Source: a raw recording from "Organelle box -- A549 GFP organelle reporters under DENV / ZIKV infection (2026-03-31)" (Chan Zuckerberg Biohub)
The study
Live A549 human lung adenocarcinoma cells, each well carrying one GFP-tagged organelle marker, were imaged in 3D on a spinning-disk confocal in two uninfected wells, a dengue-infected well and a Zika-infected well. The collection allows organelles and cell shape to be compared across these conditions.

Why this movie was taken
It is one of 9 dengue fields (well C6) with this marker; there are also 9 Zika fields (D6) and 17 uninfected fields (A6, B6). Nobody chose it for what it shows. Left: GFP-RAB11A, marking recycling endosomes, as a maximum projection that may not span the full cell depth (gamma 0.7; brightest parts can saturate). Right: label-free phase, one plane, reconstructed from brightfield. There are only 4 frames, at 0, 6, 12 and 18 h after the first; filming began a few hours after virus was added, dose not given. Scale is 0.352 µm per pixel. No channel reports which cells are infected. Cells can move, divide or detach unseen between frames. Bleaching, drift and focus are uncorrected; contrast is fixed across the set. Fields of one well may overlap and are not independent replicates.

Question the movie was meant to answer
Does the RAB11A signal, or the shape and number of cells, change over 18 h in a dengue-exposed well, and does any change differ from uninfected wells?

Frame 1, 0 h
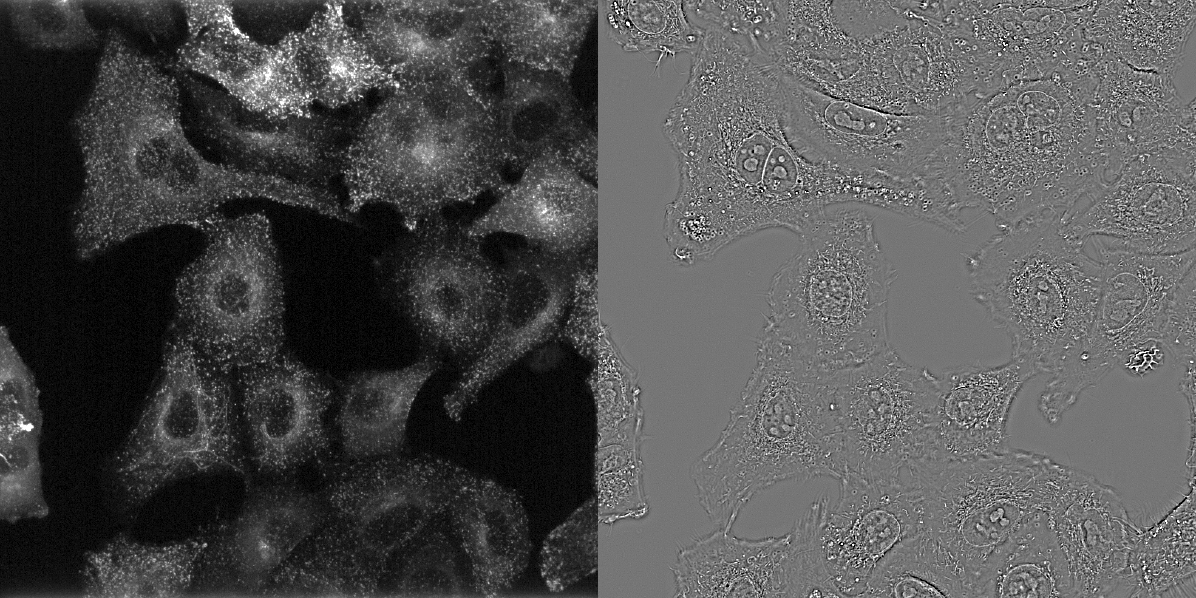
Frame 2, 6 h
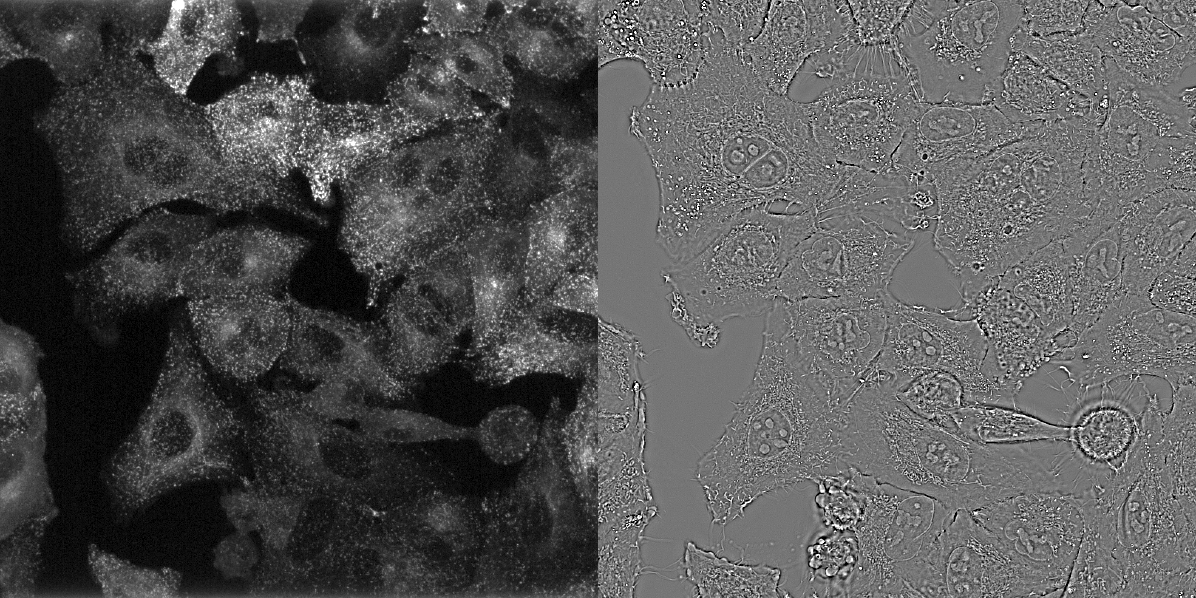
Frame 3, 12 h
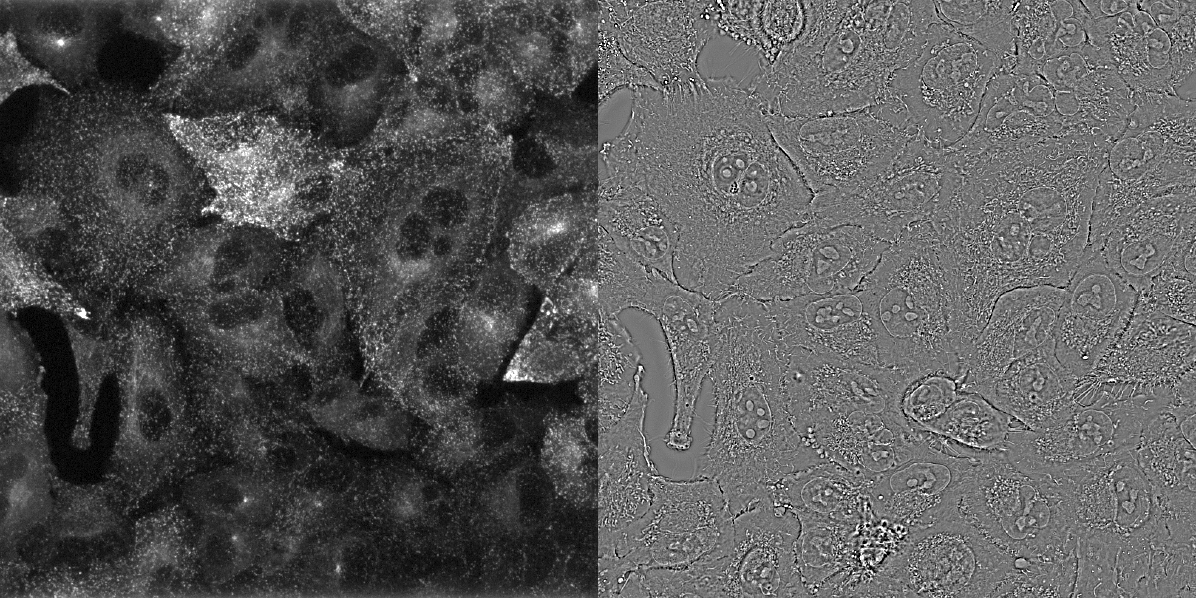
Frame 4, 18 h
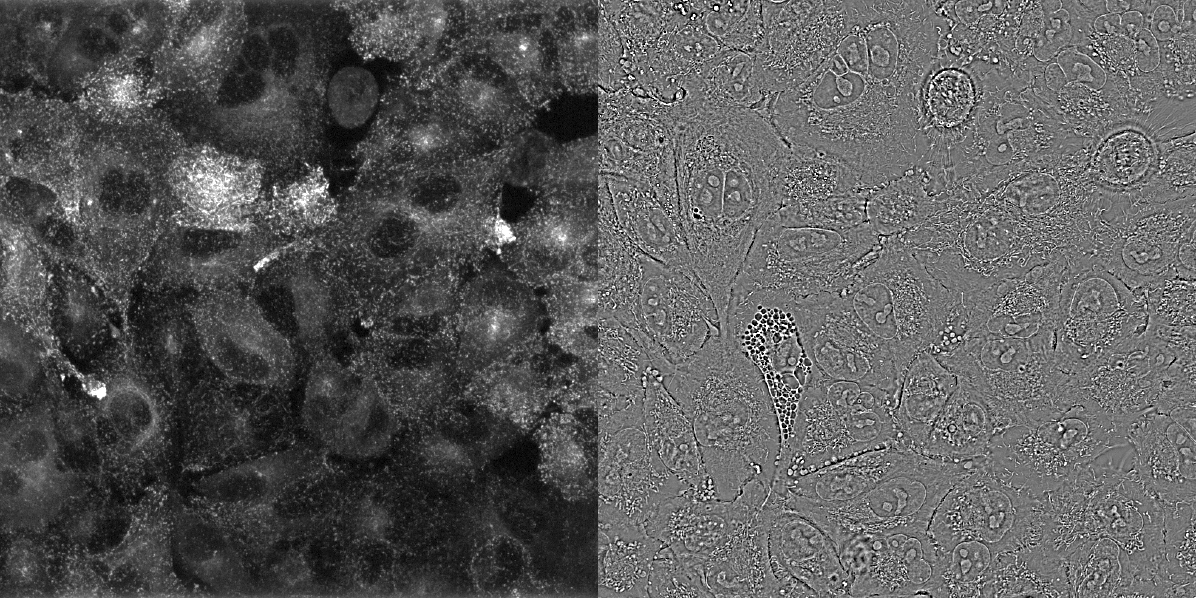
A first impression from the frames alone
One cell is packed with uniform vacuoles while its neighbours look normal; RAB11A over it is weak apart from a possible small streak-like focus. Seen: by 18 h one tapered cell is filled with closely packed vacuoles of similar size, dark in phase. No comparably packed spread cell is visible in this field at 12 h. By position, RAB11A there looks dim, with sparse puncta and a short central streak rather than rings around the vacuoles. Neighbours touching it have no such vacuoles, so a well-wide medium or osmotic effect is less likely. Inference: the vacuoles could be swollen late endosomes, lysosomes or macropinosomes (methuosis-like), dilated ER (paraptosis-like) or lipid. Infection of this cell is possible but untested, and a similar cell with fewer vacuoles occurs in an uninfected field. Whether the recycling pool shrinks or is only pushed aside is the new question.

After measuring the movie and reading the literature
Two dengue-well cells packed with probably watery vacuoles
At the last time point, one cell in each of two dengue-well fields was packed with vacuoles about 1.5 micrometres wide while adjoining cells looked normal, and the recycling-endosome signal was slightly weaker over the vacuoles than between them, with no clear loss of endosomes; whether dengue caused this is untested.

Three tests that would decide the matter cannot be run: whether these cells are infected, what membrane bounds the vacuoles, and how often such cells occur. Cause and mechanism are untested.

What is seen is clear. At 18 h one tapered cell is a foam: at least fifty round compartments, median 1.4 µm, fill about 40% of its cytoplasm, and a few larger ones press on its nucleus, while touching neighbours look ordinary. A count of compact dark bodies gives 29 per 30-µm box, against at most 8 in the movie's earlier frames.

One more cell, in the only other dengue field opened, is packed the same way at 18 h (score 20, median 1.5 µm). Its likely precursor, matched by nuclear position, looked normal at 12 h; this is inferred. That makes two cells, in two of two dengue fields, none in three uninfected or one Zika field. Excluding the discovery field, it is one of one against none of three. An uninfected field holds a small vacuole cluster, a cruder detector did not separate conditions, and the final one was tuned after seeing the cells.

The RAB11A claim needs trimming. The main cell is dimmer than its surroundings but at the 8th percentile of random placements. Puncta are near neighbour density at two thresholds and 27% fewer at the strictest; in the second cell they match neighbours throughout. The streak is real but not unusually strong, and the second cell has no convincing equivalent. In both cells GFP is 16-24% lower in lumens than walls, and the match with phase peaks at zero among 961 coarse shifts, though correlations are small (0.13, 0.19). Lumens are no darker than the nucleus, so exclusion is partial in these images. Displacement fits better than loss, but is not proven.

Processing cannot readily make the vacuoles: neighbours in the same phase plane lack them. It can affect their meaning. Reconstruction may alter contrast, so watery rather than fatty content is inferred from bright nucleoli and dark lumens. The GFP maximum projection adds signal from above, below and overlapping cells, which dilutes lumen contrast and could hide loss of puncta. Membrane rings cannot be resolved.

The nearest opened account is Zika's ER-derived vacuolation with paraptosis-like death (PMC6971992). Methuosis vacuoles with little Rab11 (PMC3118192) fit equally; dengue coculture vacuolates monocytes (PMC8121593). The record has no paper and mentions no vacuoles. What is left as new is two dengue-well A549 cells with live RAB11A position. I put dengue causation at about 40%. A blind count over all 35 fields, with the SEC61B line, would decide more.

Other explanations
1. Dilated ER (paraptosis-like), about 37%. For: dengue replicates at the ER; Zika precedent (PMC6971992, PMC7508361). Against: no ER marker.
2. Late-endosome/macropinosome swelling (methuosis-like), about 35%. For: A549 can vacuolate this way (PMC9267113); such vacuoles show little Rab11 (PMC3118192). Against: no LAMP1 or fluid tracer; not separable from rival 1 here.
3. As cause: spontaneous stress or early death unrelated to virus, about 50-55%; compatible with 1 or 2. For: vacuole cluster in uninfected1_6; only 2 cells. Against: no fully packed cell in 12 uninfected frames.
4. Lipid droplets, about 12%. For: round, similar in size, touching. Against: dark contrast, polygonal packing. Reconstruction or defocus could invert contrast; no lipid stain, so not excluded.
5. Blebbing or apoptotic bodies, about 3%. The blebs seen in uninfected2_6 are bright bodies at the cell edge.
6. Reconstruction artefact or misregistration, below 2%: normal neighbours in the same plane, independent GFP match, a second cell.
7. Real loss of RAB11A signal, about 15%. For: main cell dim (181 vs 260) and 27% fewer bright puncta. Against: equal or near-equal counts at lower thresholds and in DENV_5 (13.1 vs 12.7; 10.0 vs 9.7). Projection can mask a loss by adding signal from overlapping cells.

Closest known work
Nearest opened: PMC6971992 (review), citing Monel et al. 2017 for ER-derived vacuoles and paraptosis-like death with Zika. Same: flavivirus, massive vacuolation. Differs: Zika, ER origin, no RAB11A. Left as new here: a dengue-well A549 instance, 2 cells, with live RAB11A position relative to the vacuoles; infection unproven.
PMC5470047 (Monel et al. 2017): attempted, not in the open collection; known only through citing papers.
PMC7508361 (opened): Zika-infected myoblasts, vacuolation by EM at 48 h. Differs: virus, cell type, no live marker.
PMC9555206 (opened): Zika vacuoles in neural progenitors. Differs likewise.
PMC8121593 (opened): dengue coculture vacuolates monocytes (82.5% vs 24.1% mock, 24 h), linked to TNF-alpha. Same virus; differs in cell type, frequency, stain.
PMC3118192 (opened): drug-induced methuosis in glioblastoma; vacuoles Rab7/LAMP1 positive, little or no Rab11. Same: vacuoles without Rab11. Differs: drug.
PMC9267113 (abstract; opened, limited passages): Jaspine B causes methuosis in A549. Same line, no virus.
PMC11496782 (opened): label-free imaging of JEV-infected Vero cells; dark perinuclear convoluted membranes, no vacuole-packed cell in the passages read.

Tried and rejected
First detector did not separate the conditions: a Zika edge cell scored 44, above both vacuolated cells (43, 42), and blebbing uninfected cells reached 33; inspection showed blebs, dying or edge cells. The replacement, whose shape criteria were set after seeing the cells and so is not blind, scores them 29 and 20, nothing else above 8 apart from a 10 from the tail of the main cell.
Automatic mask for DENV_5 leaked into the cell below; hand-drawn outlines used.
DENV_3/DENV_5 overlap: cross-correlation offsets disagreed between 0 and 18 h, so no overlap is shown and none formally excluded; the two cells differ in shape, nucleus and neighbours at the same nominal time, so are not one cell.
RAB11A streak as a general feature: not supported. In DENV_5 the brightest focus lies at the outline's edge, 2.8% of signal, probably a neighbour's.
Marked loss of RAB11A puncta: not supported, modest loss possible.
Not done: 7 dengue, 8 Zika and 14 uninfected fields, other marker lines, blind scoring, total cell counts (limit of five other movies).

